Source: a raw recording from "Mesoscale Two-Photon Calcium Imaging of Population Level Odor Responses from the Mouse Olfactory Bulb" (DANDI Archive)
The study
The authors image glomeruli on the dorsal surface of both olfactory bulbs in awake, head-fixed mice on a running wheel, and ask how odours are represented across the glomerular population during an odour and after it ends.

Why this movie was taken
It is one trial of many, not chosen for what it shows. In the block protocol, four odours are each given 10 times for 5 s, 55 s apart; this is the session's first allyl sulfide presentation, at 9.8 to 14.9 s. The male Thy1-GCaMP6f mouse has a chronic cranial window; GCaMP6f brightens as calcium rises. Top panel: two-photon fluorescence. Bottom panel: change from the pre-odour mean (dark grey none, white a rise, black a fall; -51% to +170%). Three strips are stitched; black margins were not scanned. Six raw frames (14.9 Hz) are averaged per movie frame, about 0.4 s each, over 59.53 s. Pixels are 5 µm. Wheel speed is above zero only in the 3 s bins from 9 to 21 s. Both panels are smoothed and dim pixels damped in the lower one; motion and bleaching are uncorrected, so tissue shifts can mimic signal. The picture may be rotated or mirrored.

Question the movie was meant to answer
Does glomerular fluorescence change around the odour presentation and, if so, where, when and in which direction?

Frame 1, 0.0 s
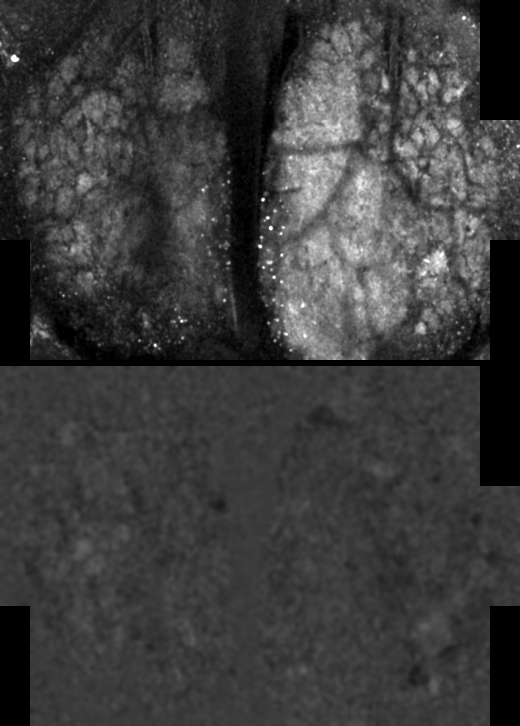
Both olfactory bulbs are at rest before the odour, separated by the dark midline gap. In Thy1-GCaMP6f mice the sensor is known to be mainly in mitral and tufted cells, the bulb's output neurons. Their dendritic tufts fill the glomeruli, which appear here as rounded, closely packed patches with dim borders, clearest laterally in each bulb. Each glomerulus receives axons from sensory neurons expressing one receptor type, so an odour normally excites a particular subset, while periglomerular and short-axon cells can inhibit others. The smoother, bright tissue nearer the midline in one bulb is probably dendrite-rich external plexiform layer, cut where the plane passes beneath the glomeruli. Vessels cross it as dark branches, and the scattered bright points may be labelled cell bodies.

Allyl sulfide from 9.8 s will test which glomeruli gain or lose calcium, and whether any change outlasts the odour. For now, the mouse is not running and the change map is nearly uniform. A few lateral glomerular areas sit slightly above the pre-odour mean and a few small patches below it, consistent with weak spontaneous or breathing-related activity, though slight tissue movement could do the same. Resting brightness differs between the bulbs, but expression and focal depth also set it, so it does not rank their activity.

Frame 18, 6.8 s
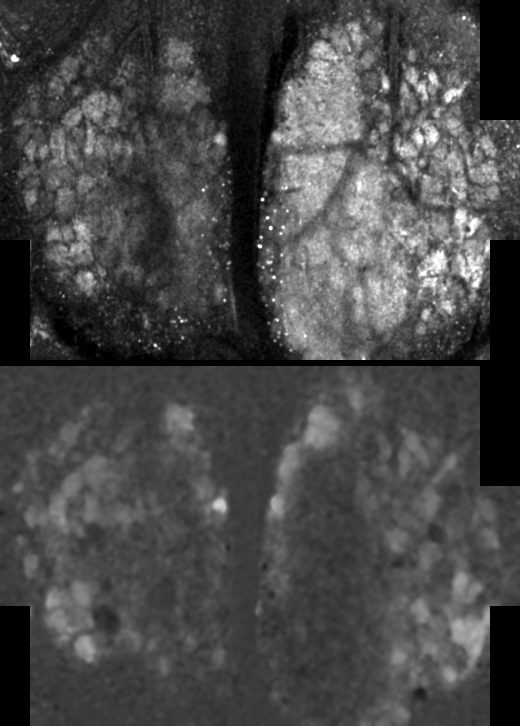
Glomeruli in both bulbs become active together about 3 s before allyl sulfide arrives, so this is not a response to the delivered odour. Until 5.6 s they only fluctuate weakly, including a shallow dip of several per cent in both bulbs from about 1 to 4.4 s. At 6.4 s one midline-facing glomerulus in the dimmer bulb and a far-lateral one in the other are already bright. By 6.8 s calcium has risen across many lateral glomeruli, along the rims facing the midline and in a midline-side group at the same end of each bulb, while a few neighbours stay below baseline.

The near-mirror pattern suggests input shared by both bulbs. A bout of fast sniffing is a likely cause, since airflow and background odours can drive sensory neurons and, through them, mitral and tufted cells; arousal could contribute. Breathing is not shown, and wheel speed is still zero. Whole glomeruli brighten while vessels hold position, so sideways movement is a poor explanation, though a small focus shift cannot be excluded. The smooth central tissue barely changes, consistent with its lying outside the glomerular layer. Because this burst falls before the odour, it probably raises the baseline and makes quiet moments look slightly suppressed.

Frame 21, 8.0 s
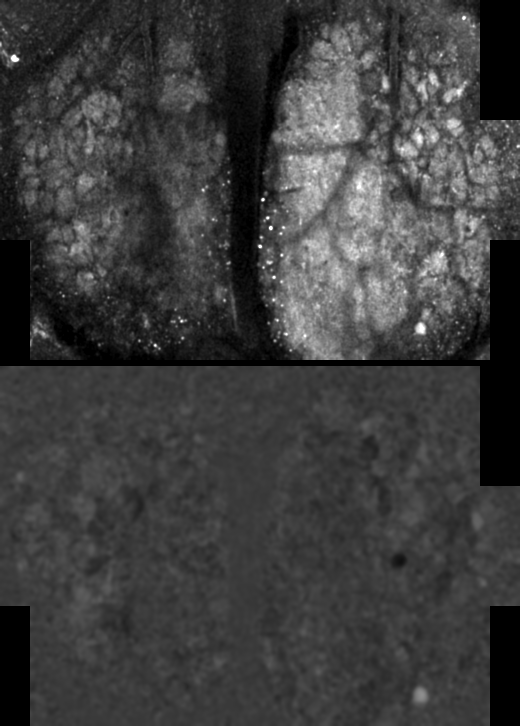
The shared burst ends before allyl sulfide arrives, as calcium falls back to the pre-odour mean in most glomeruli of both bulbs within about 1.2 s. The brightest midline-facing glomerulus of the dimmer bulb drops steeply by 7.2 s, while the rim of the brighter bulb and many lateral glomeruli fade more gradually through 7.6 s. GCaMP6f itself takes a few hundred milliseconds to decay, so the excitatory drive probably stopped near the start of this interval, as expected if a brief sniffing bout ended.

Several glomeruli that were low during the burst return toward baseline, which fits transient inhibition, probably through periglomerular or short-axon cells. One in the brighter bulb, at the end of the lateral field farthest from the midline-side group, goes further: it climbs from about 20% below baseline to about 60% above as the others fade. Rebound after inhibition or separate spontaneous input could explain this. Another, much nearer the long vessel and over half a millimetre away, is now about 30% low. These isolated changes in opposite directions argue against a bulb-wide focus shift, and neither is an odour response.

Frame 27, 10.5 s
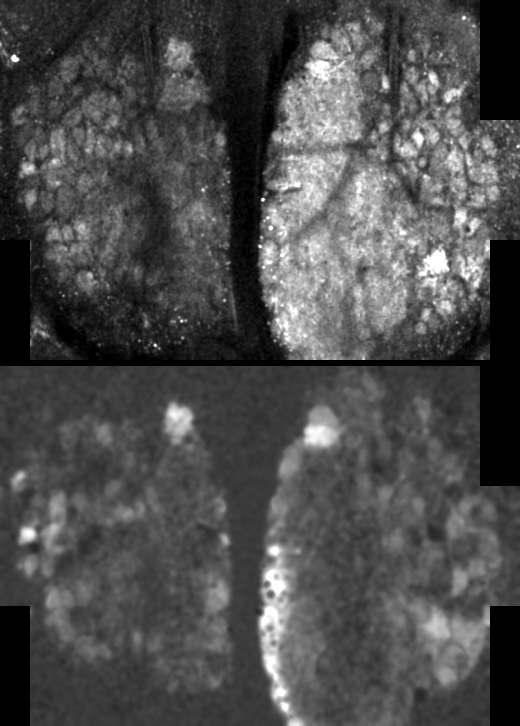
Glomeruli in both bulbs are now excited just after allyl sulfide onset, following a brief suppression of a few. From 8.4 to 9.3 s activity stays near baseline. Around odour onset, at 9.7 to 10.1 s, a few sharply bounded lateral glomeruli drop together in both bulbs by about 30–40%, too patchy for a simple focus change. Because they fall in step before any wide excitation, a shared pause in tonic sensory drive fits at least as well as lateral inhibition, and the 9.7 s average may straddle the odour's start.

By 10.5 s calcium climbs steeply in a midline-side glomerular group at matching positions in the two bulbs and in subsets of lateral glomeruli, including one at the dimmer bulb's lateral edge that starts by 10.1 s. This is consistent with sensory axons exciting mitral and tufted tufts. A sniff or arousal could contribute, as in the earlier burst.

The flare along the midline rim of the brighter bulb is less certain: it begins at 10.1 s, and its bright points do not rise with the surrounding tissue. Running registers from the 9–12 s bin, so a depth shift may inflate it, though vessels crossing the smooth tissue keep their contrast, so such a shift would have to be local to the rim.

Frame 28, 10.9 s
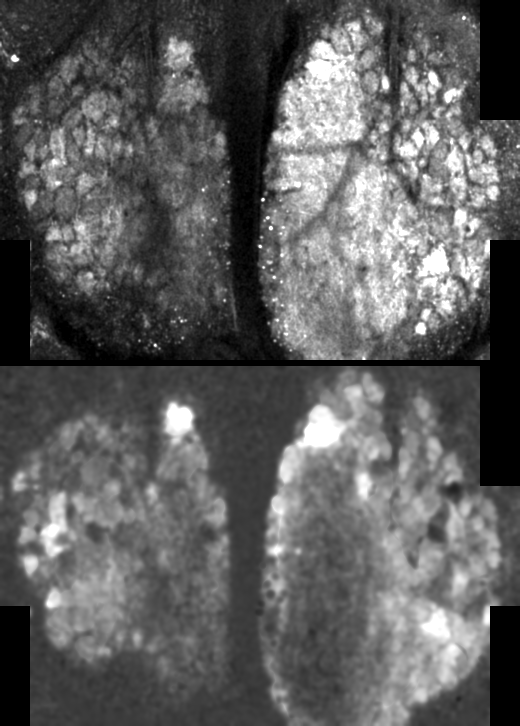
Excitation spreads from a few glomerular groups to much of both bulbs about 1 s after allyl sulfide onset. The matching midline-side groups strengthen further, and many lateral glomeruli that were near baseline at 10.5 s now rise, each to its own level. Sensory axons probably drive the strongest ones. The broad, weaker component could equally come from faster sniffing or arousal at running onset, as in the pre-odour burst, so one trial cannot assign it all to the odour.

A few sharply bounded lateral glomeruli in the brighter bulb stay or fall below baseline while their neighbours brighten. This fits lateral inhibition, probably through periglomerular or short-axon cells, and argues against a uniform focus change. The smooth central tissue rises less than the glomeruli, but by nearly 30%, unlike in the pre-odour burst when it barely moved. Mitral and tufted dendrites outside the glomeruli may now be active too, though light from neighbouring depths could add to it.

The flare along the brighter bulb's midline rim largely collapses within 0.4 s, just as glomeruli elsewhere climb. That mismatch strengthens the depth-shift explanation, although individual glomeruli farther along the same rim do rise.

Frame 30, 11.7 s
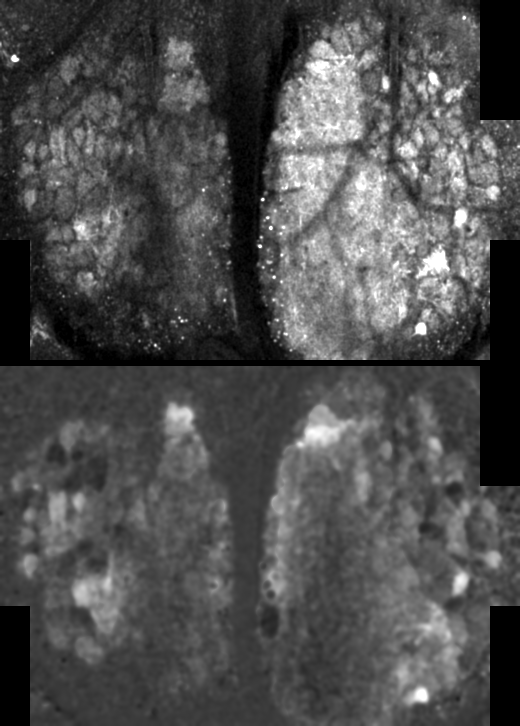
The broad excitation collapses while allyl sulfide is still flowing, leaving a sparser, more selective pattern. At 11.3 s calcium is still near its peak across both bulbs, yet the lateral glomeruli that dipped together at odour onset have already dropped back to about baseline in both. Within the next 0.4 s the average lateral signal halves. The matching midline-side groups also weaken but stay well above baseline; in the brighter bulb, one part of the group falls faster than its neighbour, suggesting separate glomeruli. The end of a sniffing bout could explain this synchronous drop, with receptor adaptation and local inhibition contributing.

Some glomeruli do not follow the drop. Two lateral ones in the brighter bulb and a cluster in the dimmer bulb, all strongly raised since 10.9 s, stay high and now stand out as several neighbours sink to or below baseline. Stronger or steadier odour drive is the simplest explanation, since the cluster and one of the two were not excited at 6.8 s in the pre-odour burst. A uniform focus shift could not easily spare them. Running continues, however, so local tissue movement remains possible, particularly along the brighter bulb's midline rim, where brightness briefly recovers at 11.3 s beside a new dark patch.

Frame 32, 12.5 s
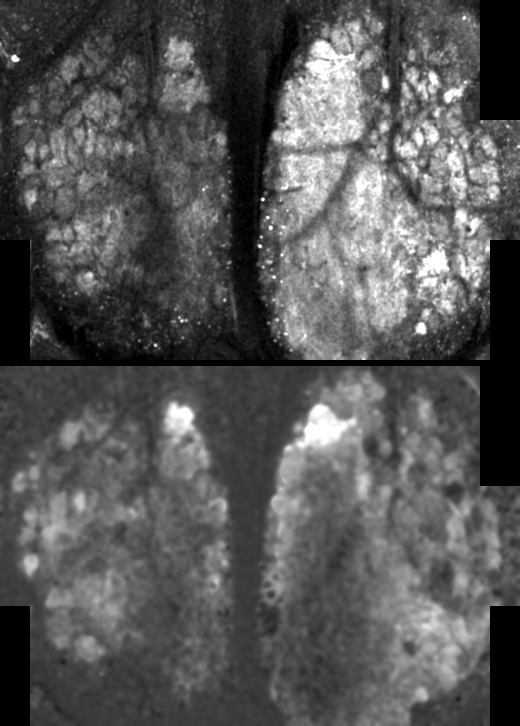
The matching midline-side glomerular groups regain strong excitation while allyl sulfide still flows. Both climb by 12.1 s and stay high at 12.5 s; in the brighter bulb, the part that had dropped faster now rejoins its neighbour. This rebound weakens receptor adaptation as the main cause of the earlier drop and fits renewed sniff-driven sensory input to mitral and tufted tufts, though running-related arousal could add to it.

A weaker, broader rise returns with it: in the dimmer bulb, most lateral glomeruli that had fallen below baseline recover by 12.1 s. The bright cluster there and the two bright lateral glomeruli in the other bulb stand out less against it. They ease from their peaks but remain roughly 60–115% above baseline, so their drive is sustained and they too are candidates for an odour response. In the brighter bulb, small dark patches appear or persist among excited neighbours, including one beside the midline-side group, probably through local inhibition. Dark spots along its midline rim remain suspect for movement.

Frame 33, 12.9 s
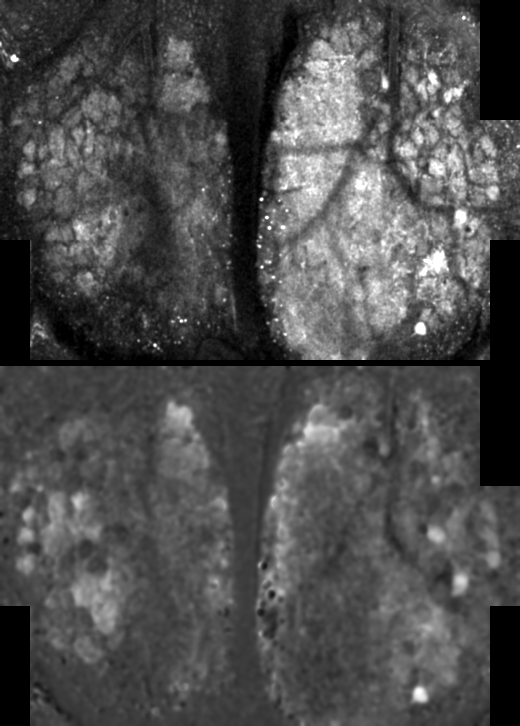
Excitation in the matching midline-side glomerular groups weakens again within 0.4 s, while allyl sulfide still flows, and a sparser lateral set stands out. Both groups stay well above baseline; in the brighter bulb both parts fall this time. Most of the weaker lateral rise fades too.

Against this decline, the two lateral glomeruli of the brighter bulb that stayed raised since onset strengthen again, and a third, near baseline until 12.5 s, jumps to about 100%, some 3 s into the odour. The dimmer bulb's cluster holds or climbs slightly beside a patch that now dips below baseline. Delayed sensory drive or release from inhibition when the others quieten could explain the late riser. The continuing activity of the rest, through two bulb-wide drops, points to steady odour input.

A lateral vessel now stands out as a dark line and the midline-rim spots sharpen as the tissue moves sideways by one to two micrometres, which hardly explains such isolated rises.

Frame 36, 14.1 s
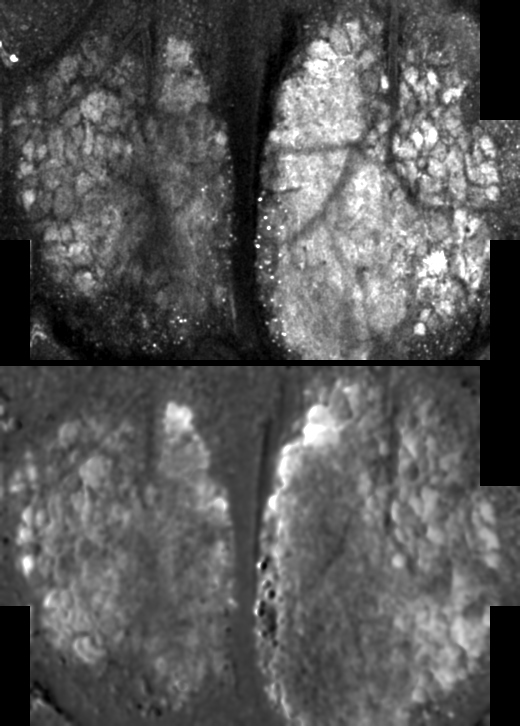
The midline-side glomerular groups in both bulbs reach strong excitation for the third time while allyl sulfide flows, which fits sustained odour drive modulated by sniffing or arousal. In both bulbs they stay low at 13.3 s, rise by 13.7 s and are strongly active at 14.1 s.

The selective lateral set is less conspicuous among weaker, widespread excitation, but it does not switch off. The dimmer bulb's cluster dips at 13.3 s and recovers by 13.7 s. The isolated glomeruli of the other bulb ease by about a third to a half yet stay roughly 50–85% above baseline; one is about 110% at 14.1 s. Simple alternation through lateral inhibition therefore explains little of this, and continuing odour drive under a fluctuating shared signal fits better. A few glomeruli at the dimmer bulb's lateral edge stay bright throughout. The dark neighbour beside the midline-side group returns to about baseline by 14.1 s.

Midline rims also brighten, but paired bright and dark edges at 14.1 s, when the tissue has shifted sideways by about 5 µm, make fine lateral differences uncertain.

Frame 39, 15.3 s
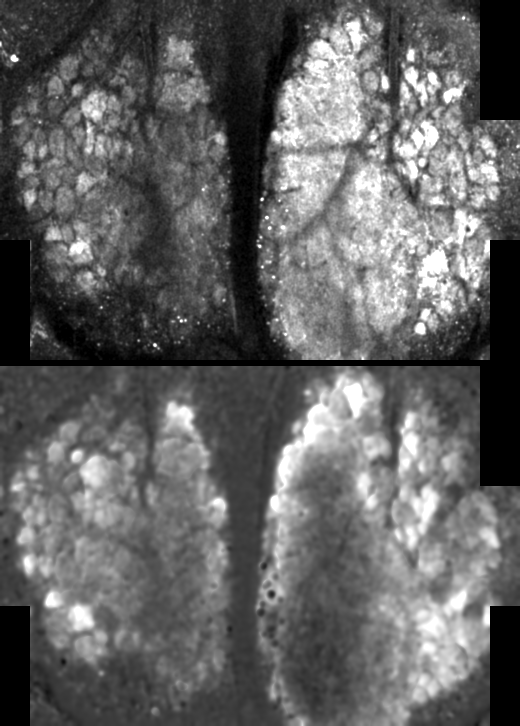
Excitation surges across both bulbs just after allyl sulfide ends, recruiting many glomeruli that were only moderately active during the odour. The midline-side groups stay strong throughout. Lateral glomeruli change little at 14.5 s and begin rising at 14.9 s, an average that may straddle odour offset. By 15.3 s many brighten sharply, most of all the lateral glomeruli that dipped together at odour onset, now about 150% up in both bulbs at once. A neighbour of the brighter bulb's midline-side group, strong only near 11 s before, joins them.

One glomerulus beside the brighter bulb's long vessel is at baseline at 14.5 and 14.9 s, then rises above 100%. Release from lateral inhibition or fresh sensory input could do this. A sniff carrying lingering odour, arousal, or a true offset response could each drive the surge; the similar pre-odour burst cautions against calling it odour-specific. Smooth central tissue does not rise, making a general focus shift unlikely, though running continues.

A few glomeruli do the opposite. The dimmer bulb's cluster and the brighter bulb's late-rising glomerulus, both raised during the odour, fall as it ends while their neighbours surge. That is what loss of odour-specific drive would look like.

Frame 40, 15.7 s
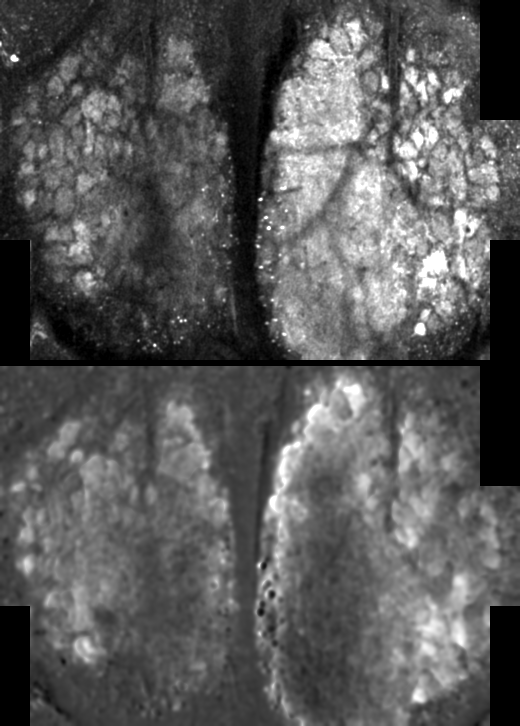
The post-odour surge breaks within about 0.4 s in both bulbs: average calcium falls by roughly a quarter, and by about a half in the lateral glomeruli that had surged most. The midline-side groups weaken too, more in the dimmer bulb, but stay well above baseline. So near-synchronous a fall resembles the earlier ones before and during allyl sulfide, and probably reflects a pause in sniff-driven sensory input or a drop in arousal, now perhaps with odour clearing. Most of the surge's peak was therefore brief, although much activity remains.

The decline is uneven: a patch at the brighter bulb's far lateral side and a few glomeruli at the dimmer bulb's lateral edge remain active. These could carry lingering odour input or persistent output-neuron firing, though slow indicator decay adds to any residue this soon. The dimmer bulb's cluster that was raised through the odour is now almost back to baseline.

The brighter bulb's midline rim looks strong, but a new dark strip runs beside it and its spots show paired bright and dark edges. Running-related tissue shift therefore probably inflates that rim.

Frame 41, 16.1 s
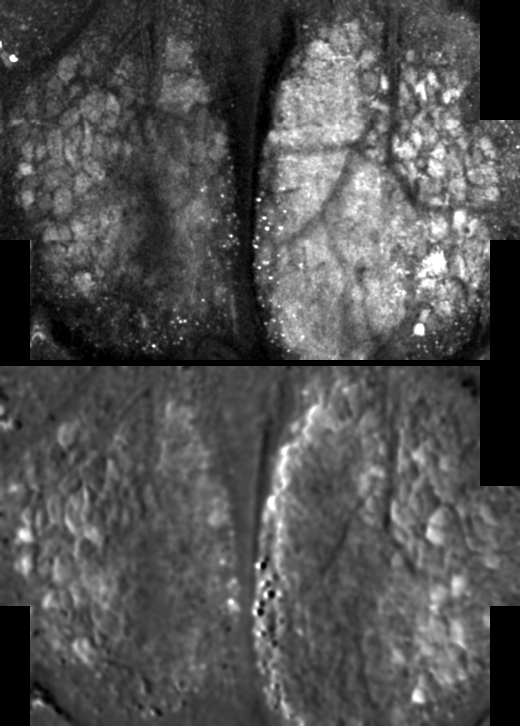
The midline-side glomerular groups fall further in both bulbs about 1.2 s after allyl sulfide ends, to their lowest since onset, but they do not go silent. The dimmer bulb's group and the lower-firing part of its partner drop to about a third of their 15.3 s level, still around 50% above baseline, while the adjoining part of the brighter bulb's group stays above 100%. This fits weakening sensory drive to mitral and tufted tufts as odour clears, although another sniffing pause could contribute.

Lateral activity thins further beside the long vessel, and the lateral glomeruli that led the surge are down to about 5–30% in both bulbs together. A few glomeruli stay bright at the dimmer bulb's lateral edge and in the brighter bulb's lateral cluster. The brighter bulb's late-rising lateral glomerulus, which had faded at 14.9–15.7 s, brightens again to about 100% as the others quieten, perhaps through release from inhibition or separate input.

Tissue also shifts sideways by 8–9 µm, the largest displacement of the trial: glomeruli, vessels and bright points gain paired bright and dark edges. That makes small lateral differences and the persistent midline rim unreliable, but edge effects do not easily explain changes across whole glomeruli.

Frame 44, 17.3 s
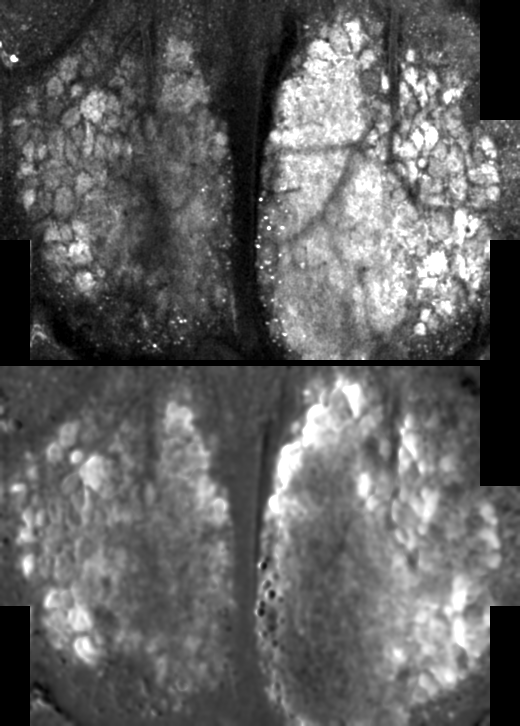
Glomeruli in both bulbs enter a second post-odour surge, peaking so far at 17.3 s, about 2.4 s after allyl sulfide ends. It comes in two steps: by 16.5 s calcium rises in the far-lateral clusters and along the midline-facing glomeruli, it holds or eases slightly at 16.9 s, and then it climbs sharply within 0.4 s. Glomeruli on both sides of the brighter bulb's long vessel and a large lateral glomerulus in the dimmer bulb join in.

Midline-side glomeruli rise again too, so the partial loss at 16.1 s cannot be read simply as odour clearing; a pause in sniffing now fits better. Renewed sniffing could draw in lingering odour, and arousal during continued running could add to it; a response timed to offset is less likely. The dimmer bulb's cluster that was raised through the odour stays near baseline, so it does not share this drive.

The lateral glomerulus that flared at 16.1 s fades as others climb, and a patch medial to the long vessel stays near baseline, perhaps through local inhibition. Displaced midline-rim spots still indicate tissue shift, but whole-glomerulus rises in both bulbs exceed edge effects.

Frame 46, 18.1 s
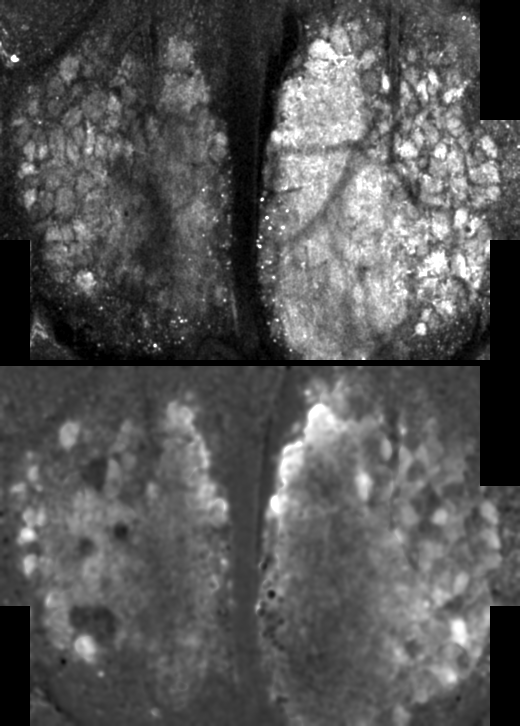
The second post-odour surge drains from the lateral glomeruli of both bulbs, and a few swing from strong excitation to slightly below baseline about 3 s after allyl sulfide ends. Most of the decline comes by 17.7 s, flattening the lateral glomeruli beside the brighter bulb's long vessel. By 18.1 s, in the dimmer bulb, the large lateral glomerulus that joined the surge and part of the lateral cluster are dark, as are two smaller glomeruli. The brighter bulb's matching lateral glomeruli fall in step, to about 20%. Loss of shared, sniff-driven input could end the surge, with local inhibition possibly deepening the drop. The pre-odour burst also raised the reference, so a return to quiet may look like suppression.

The midline side does not collapse. The midline-side groups and midline-facing glomeruli stay roughly 90–165% up in both bulbs, so their drive outlasts that of the lateral field. The glomerulus medial to the long vessel, a far-lateral one and several at the dimmer bulb's lateral edge also stay high. Tissue is now almost back in register, so these whole-glomerulus differences are more trustworthy, though midline-rim spots remain displaced.

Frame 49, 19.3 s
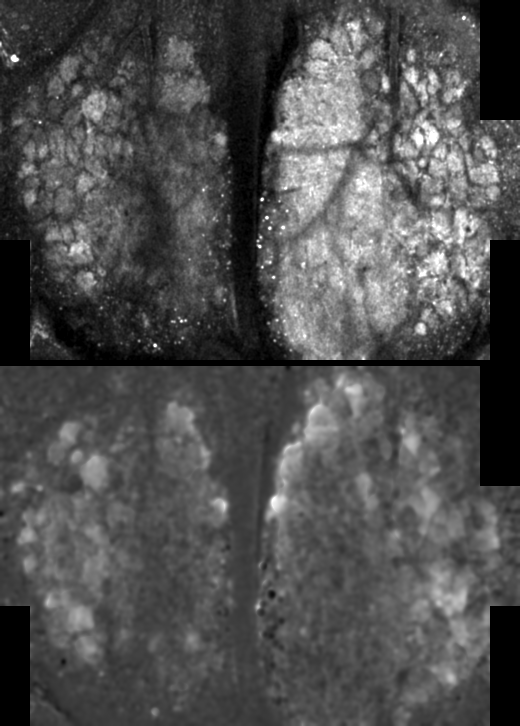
Activity reshuffles across the glomeruli of both bulbs instead of surging again everywhere. In the dimmer bulb two lateral glomeruli that had fallen below baseline partly recover by 18.5 s, and by 18.9 s both are about 85–95% up; they hold there at 19.3 s. Their partners in the brighter bulb, which had fallen without dropping below baseline, climb in the same frame to about 70–100%. Rebound after inhibition could add to this, but so simultaneous a return in both bulbs points to shared sensory input to glomeruli with similar tuning.

In the brighter bulb, the glomerulus medial to the long vessel and the far-lateral one that stood out at 18.1 s fade, while several lateral to the vessel and a broader lateral cluster rise. Midline-facing glomeruli decline steadily; a small pair at matching positions across the midline stays bright. Lingering odour could sustain that pair, though edge movement may contribute.

Running continues. Slight depth movement could exaggerate some differences, but not easily the opposite changes between neighbours.

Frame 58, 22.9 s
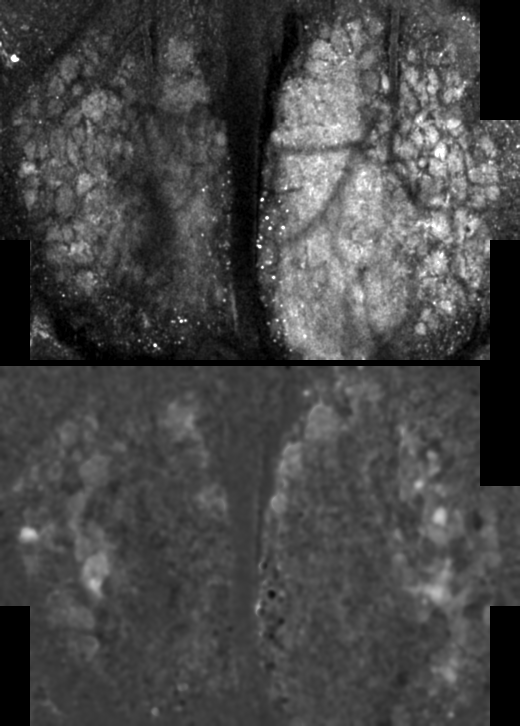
Widespread excitation drains from both bulbs as running ends, leaving a sparse set of glomeruli active about 8 s after allyl sulfide stops. Calcium stays broadly raised through 20.5 s, then falls by more than half over roughly 2.4 s, around and after the last running bin. Falling arousal and slower sniffing could both withdraw drive from mitral and tufted tufts, and odour clearing may contribute. The bright midline pair fades too, so movement or arousal now seems at least as likely as lingering odour to explain it.

One glomerulus medial to the long vessel drops sharply at 20.1 s while its neighbours stay active, then recovers by 20.5 s, consistent with brief local inhibition.

The remaining activity is selective. A lateral-edge glomerulus in the dimmer bulb, raised almost continuously since odour onset, still sits above 100%, and a lateral patch there holds near 70%. In the brighter bulb, a compact glomerulus lateral to the vessel and part of the lateral cluster build up to about 100% or more as everything else fades. These outlast indicator decay and were near baseline before the odour, so they are candidates for an odour after-response, although the end of running or spontaneous drive could also shape them. Midline-rim spots remain displaced, so tissue has not fully returned to register.

